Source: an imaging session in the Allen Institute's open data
# Motor cortex cells that look like reward cells follow the last millimetre of the water port

A mouse was moving a water port toward its mouth with the activity of one neuron in its motor cortex. Several other neurons in the same field lit up when the water came, and on average they looked like reward cells. Yet the most selective of them ignored more than half of the rewards. Its response followed an accident of the machinery: the port sometimes took one extra step and stopped about 0.7 mm closer to the face. The same water, drunk at the same pace, then gave a response ten times larger.

In this one session, much of what resembles reward, or the memory of reward, in a small sample of motor cortex cells seems to concern the object in front of the mouth. Meanwhile the neuron that actually earned the water gained nothing lasting, and was slower to earn it after a reward than after a miss.

## The circuit and the task

Layer 2/3 of motor cortex lies between incoming signals about the body and the deeper cells that send commands out of the cortex. In the whisker part of mouse motor cortex, the strongest local excitatory pathway runs from layer 2/3 to layer 5 (Hooks and colleagues, PLoS Biology, 2011). What these upper cells respond to is therefore well placed to shape movement.

Here, excitatory neurons 125 µm deep in the primary motor cortex of an eight-month-old male mouse expressed the calcium indicator GCaMP6s. The experimenter picked 22 regions for live monitoring. Two largely repeated others, leaving 20 cells. They were imaged about 19 times a second, for several minutes before the task and for 19 minutes during it. Activity is given as the percentage rise in fluorescence above each cell's quiet baseline.

One cell, the conditioned neuron, controlled the port. Each trial began with the port retreating, followed 0.18 s later by a tone. Whenever the neuron's fluorescence passed a fixed threshold, the port advanced in steps of 0.685 mm, about 0.1 s behind the signal and faster the brighter the cell. Nine steps within ten seconds brought it into the reward zone, where the first lick released water and ended the advance. The mouse succeeded on 58 of 85 trials, counting an unfinished last one as a miss.

Between trials the port stayed wherever it had stopped. Each of these pauses, after rewards and misses alike, included a period programmed for blue light, typically 2.4 s long, during which the cells could not be seen. The records do not say what the light was meant to act on, or how much training the mouse had had.

## Three cells distinguish stops less than a millimetre apart

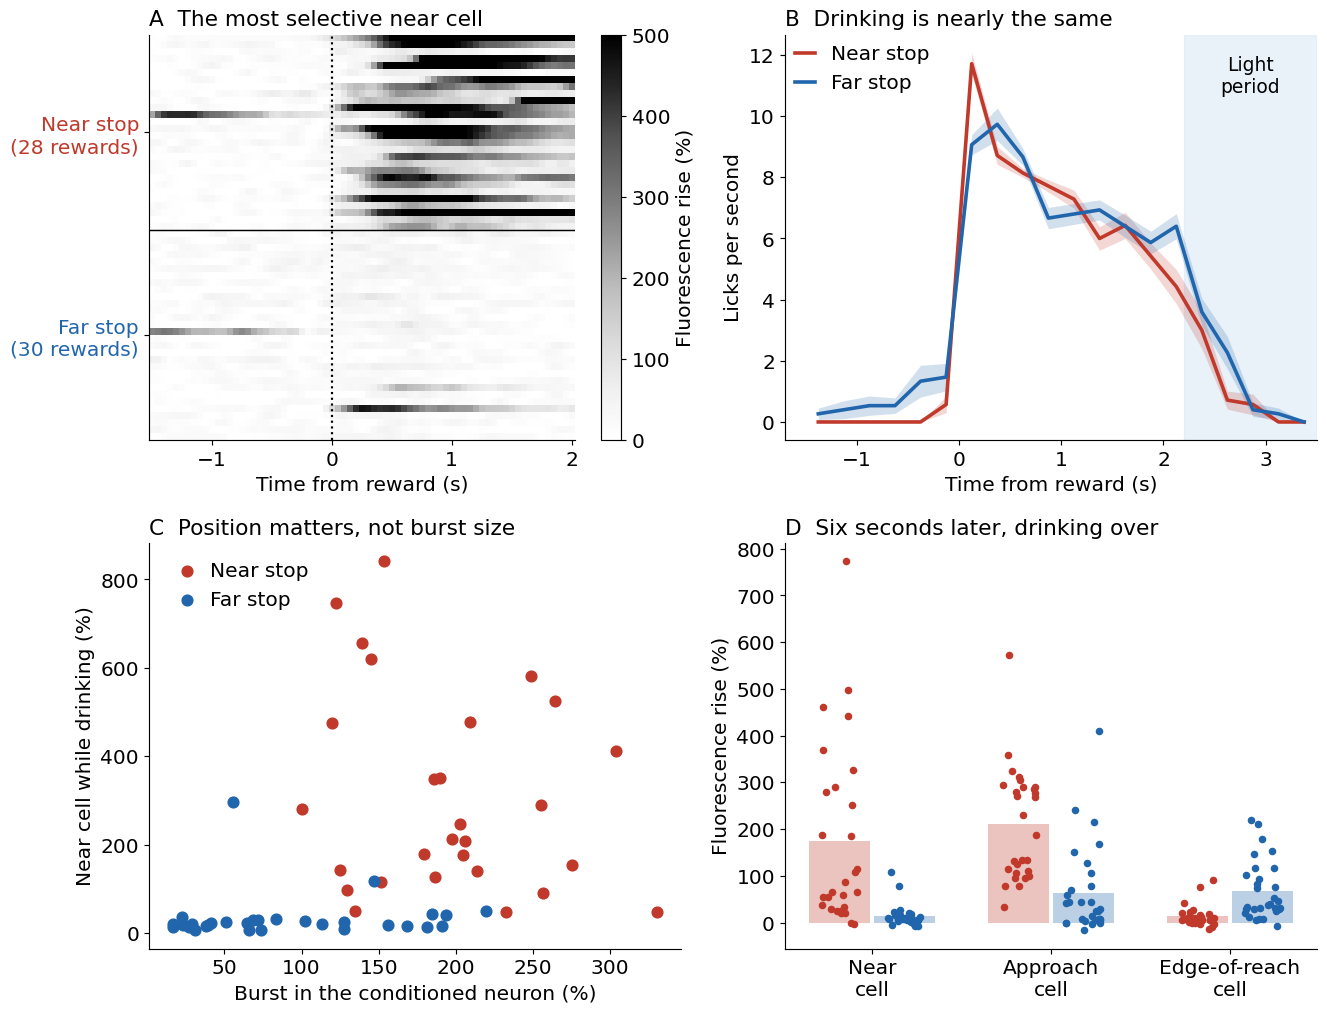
The ninth step started a race between the tongue and the motor. On 30 rewarded trials the tongue won, and the port stayed at the edge of the reward zone: a far stop. On 28 the port took at least one more step and ended 0.7 to 0.8 mm closer: a near stop.

Three "near cells" responded very differently to the two. During drinking, the most selective rose by 311% at near stops and 32% at far stops (panel A). It doubled its fluorescence on 23 of 28 near stops and only 2 of 30 far stops. The second rose by 374% against 89%, and the third by 158% against 72%. A fourth cell leaned weakly the other way, at 15% against 29%. The best single cell identified the stop on 88% of held-out trials, and the 19 cells other than the conditioned neuron together reached 95%.

The water was the same, and drinking nearly so (panel B). The mouse made 15.4 licks in the first two seconds at near stops and 15.0 at far stops, with tongue contacts lasting 61 and 58 ms.

A more serious rival is that near stops followed bigger bursts in the conditioned neuron, so the near cells might simply share its input. But among 26 trials with bursts of similar size, the most selective cell still rose by 361% at near stops and 33% at far ones (panel C). Nor were the cells just reporting an unexpectedly sudden arrival. On trials with no anticipatory licks, the contrast was 333% against 48%. The brain did sit at a slightly different depth at the two stops, but all three cells kept their preference after allowing for brain motion, approach speed, licking and time in the session.

The likely cause is physical. A closer port may touch the lips or whiskers, or call for a different shape of lick. Other work shows that tongue and jaw motor cortex encodes lick direction (Mayrhofer and colleagues, Neuron, 2019), and that whisker signals reach motor cortex through the posterior thalamus (Casas-Torremocha and colleagues, Brain Structure and Function, 2019). This session cannot choose between touch and movement.

## The position signal outlasts drinking

Licking ended about 2.4 s after the reward, just as the light period began, but the port stayed in place until a median of 6.8 s. In the last moments before it left, the most selective near cell was still at 170% after near stops and 15% after far stops (panel D above). Tongue contacts were rare by then, occurring in the last monitored second after only 3 of 58 rewards. Nor was this leftover calcium: once the port withdrew, the same cell's signal faded with a time constant of about one second. It must have been firing well after the drink.

Other cells carried the distinction too. An "approach cell", described below, stood at 206% after near stops and 64% after far stops. An "edge-of-reach cell" did the opposite, at 14% and 70%, so a near stop did not simply excite everything. From this late part of the pause, five randomly chosen cells identified the stop on 75% of held-out trials and 19 cells on 96%.

The near cells were not all alike. The one with the largest drinking response had lost its preference by the pause, averaging 47% after either stop. It may need the tongue to be moving, whereas the other two may respond to the port's mere presence, or to a posture the mouse holds because of it.

## Cells take their turns as the port approaches

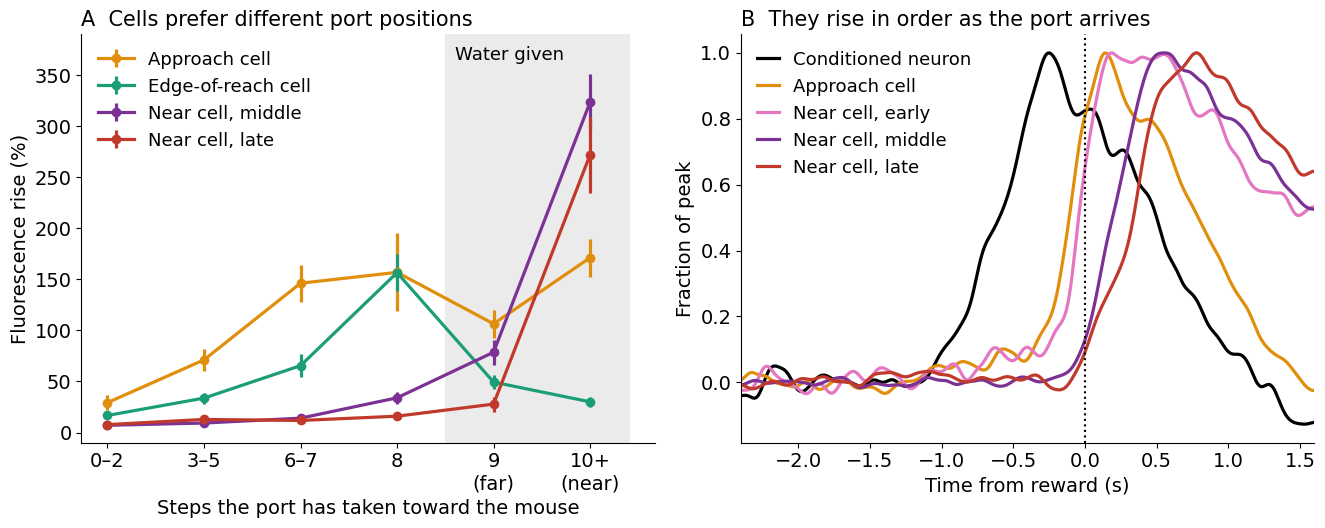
On slow trials the port lingered at intermediate positions, and different cells favoured different parts of its 7 mm path (panel A). The approach cell climbed from 29% over the first two steps to 146% at steps six and seven. It was more active at the closer position in all 22 trials that lingered at both. It also climbed on misses, from 21% to 107%, so it needed no water. Movement seemed to matter too: at those closer positions it averaged 131% just after a step and 79% after a second's standstill.

The edge-of-reach cell peaked at step eight, where the tongue could touch the port but no water was given. It averaged 157% there, 65% one or two steps earlier and 49% one step later, and the peak fell at the same place in odd and even trials. The mouse licked on 14 of the 15 trials that lingered there, so this cell may reflect a long or fruitless reach. The two most selective near cells stayed low until the last step or two.

Around a reward, the cells rose in a consistent order (panel B). The conditioned neuron reached half of its average peak 0.6 s before the water. The approach cell followed at 0.12 s before, and the least selective near cell at 0.05 s before. The other two near cells came 0.19 and 0.33 s after the water, once the port had stopped. Each step in this order held in about 99% or more of resamplings of the trials.

This looks like activity passing along a chain of connected neurons, but the order of these followers roughly matches the order of the positions at which they become active. The simpler account is that the chain runs through the outside world: one neuron moves the port, and the port recruits the others as it passes. Consistent with this, 28 large bursts of the conditioned neuron before the task left all four followers at their resting level. During the port's approach, its correlation with any other cell was at most 0.15, and all 19 together predicted only 2% of its variance in held-out data. Before the task it did share activity with one cell outside this sequence, with a correlation of 0.4.

## The pause reveals the last outcome, but not the next

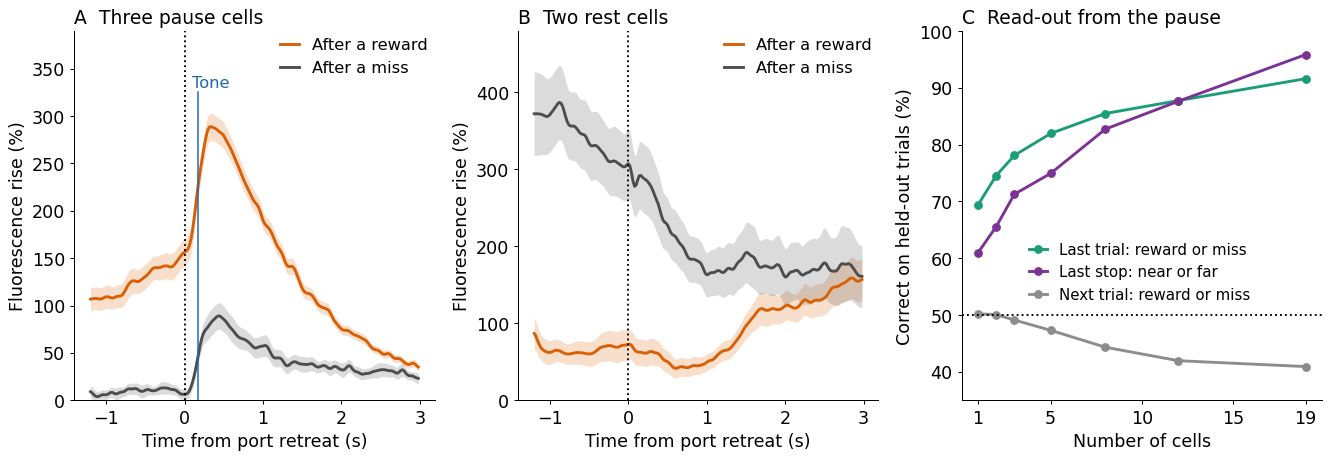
Three further cells peaked at the start of each trial and could have been taken for tone cells. But their bursts were half grown 0.12 to 0.21 s after the port's retreat, about when the tone sounded and too soon for this slow indicator to be reporting it. Much of their activity came earlier still (panel A).

These "pause cells" were fairly quiet during drinking, averaging 31%. They climbed after the light period, reaching 143% just before the port left, against 12% at the same point after a miss. They exceeded 50% after 46 of 58 rewards and 2 of 26 misses. The retreat then carried them to 238% after a reward and 68% after a miss, averaged over most of the following second. The light period occurred after both outcomes, so it cannot by itself explain the difference.

In all, 13 of the 20 cells distinguished the two kinds of pause, nine favouring reward and four favouring a miss. One randomly chosen cell reported the last outcome on 69% of held-out trials, five cells on 82% and 19 cells on 92% (panel C). Shuffled outcomes rarely gave more than 62%. Brain motion alone gave 73%, which suggests that the body was in a different state after reward, although the pause cells kept their preference when motion was allowed for. The same activity did not predict whether the coming trial would succeed: the score was 41%, within the range of chance.

Outcome signals that carry into the next trial have been reported in mouse motor cortex (Levy and colleagues, Neuron, 2020). A larger study of this task read activity before a trial as preparation, because more of it preceded faster trials (Daie and colleagues, bioRxiv preprint, 2026). The pause cells showed no such benefit, and no memory is required to explain them, because after every reward the port was still at the mouth. They were more active after near stops than far ones, at 175% against 114%, which points to the port. Against a purely positional account, they stayed quiet in two of the three misses that ended just one step short. My guess is that they respond to a nearby port once the mouse has stopped drinking from it, perhaps as it explores the port with its whiskers.

## The conditioned neuron gained nothing lasting

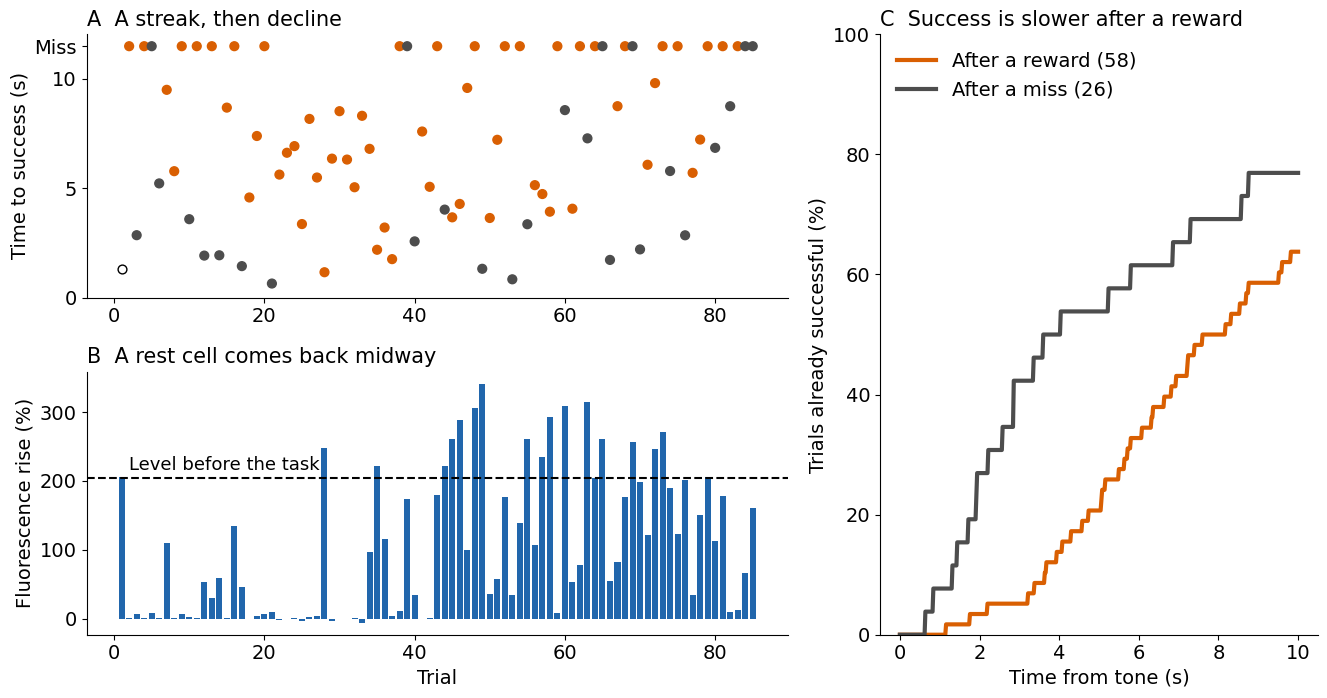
The mouse succeeded on 12 of the first 20 trials and then on 17 in a row (panel A, where orange marks trials that followed a reward and grey those that followed a miss). A streak that long arose in only 1.5% of random orderings, though it was singled out after the fact. Across successive quarters of the session, success ran at 60%, 91%, 71% and 50%. The conditioned neuron's mean activity during trials ran at 26%, 36%, 33% and 18%. Its early rise lay within the scatter between trials, and only the late fall was reliable. Its bursts before reward did not grow, with median peaks of 212% in the first half and 204% in the second.

The neuron was no more active in the task than before it, averaging 45% against 55%. Had its activity in the longest earlier recording been driving the port, it would have won about 45% of trials, compared with the real 68%. Two one-minute recordings gave 31% and 81%, so the success expected without learning is too uncertain to say that the mouse beat it.

In the larger study, conditioned neurons roughly doubled their activity and success rose over the first 40 trials. The early rise in success here fits that pattern, but it did not last. Fading thirst or effort could explain the decline, and so could a slow change in brain state. The neuron's baseline fluorescence fell by only about 3%, so a fading image is an unlikely main cause. With no light-free trials for comparison, an effect of the blue light can be neither claimed nor excluded.

## The conditioned neuron is slower after a reward

Successful trials took a median of 5.8 s when they followed a reward and 2.8 s when they followed a miss. Success came within three seconds on only 3 of 58 trials after a reward, but on 11 of 26 after a miss (panel C above). The difference was clear in the first half of the session, but smaller and uncertain in the second. Its immediate source was the conditioned neuron, which averaged 18% in the first two seconds after a rewarded trial and 55% after a miss.

The cost was mainly one of time. By the ten-second deadline, success stood at 64% and 77%, a gap too small to trust with this many trials.

Part of the effect was a head start. A new trial could not begin until the neuron had dropped below threshold, and after misses it was more often active enough to delay the start. With those delayed trials set aside, fast successes still numbered none of 43 after a reward and 5 of 14 after a miss. Among trials that began with the neuron close to baseline, the slowing was in the same direction but statistically uncertain.

Simple exhaustion after a burst seems unlikely, since in the longest recording before the task the neuron's activity bore no relation to its activity seven seconds earlier. A miss might spur the neuron on, but its level after misses only matched that before the task. My guess is that drinking and the nearby port put the circuit into a state that is unfavourable to this cell and takes a few seconds to clear. Seven of the 20 cells, the conditioned neuron among them, fell below their earlier level late in drinking, while only the three near cells stayed raised. Local inhibition could do this, but inhibitory neurons were not recorded, and the slowing was not reliably greater after near stops.

## Two rest cells mark the opposite state

The two most active cells before the task averaged 285% and 207% then. Late in drinking they dropped to 22% and 42%. In the pause they mirrored the pause cells, standing at 483% and 163% after a miss but only 83% and 48% after a reward.

One of these "rest cells" also changed over minutes (panel B above). It was largely silent through the first 42 trials, averaging 28%, and then came back, averaging 163% for the remainder. Its largest transients were about the same size early and late, so it had not merely drifted into focus. It returned a few trials after the mouse's streak ended, but it did not predict individual misses once time in the session was allowed for.

Both cells were most active when the brain was shifted slightly in depth, with correlations of about 0.7 and 0.4 in magnitude. Their signals had the fast rise and slow decay of calcium transients, which argues against a pure focus artefact. They may accompany a posture or movement that the mouse adopts when the port is away from its mouth. Calling that disengagement would be a guess.

## What this session adds

In this patch of layer 2/3, much of the activity followed the port. The eight approach, edge-of-reach, near and pause cells were strongly active, at more than twice baseline, for at most 4% of the longest recording before the task, but for 9 to 25% of the task. Between them they marked the port's approach, its final position to within one step, its lingering presence and its departure.

These are 20 hand-picked cells in one mouse, without correction for light from surrounding tissue, so the proportions do not describe motor cortex at large. Their locations were not available, and neither were the movements of whiskers and limbs. The near and far stops, inferred from the motor's step count, were also a product of the animal's own activity, not an imposed test. Placing the port at chosen distances, with and without water, would show whether position alone is enough to drive these cells.

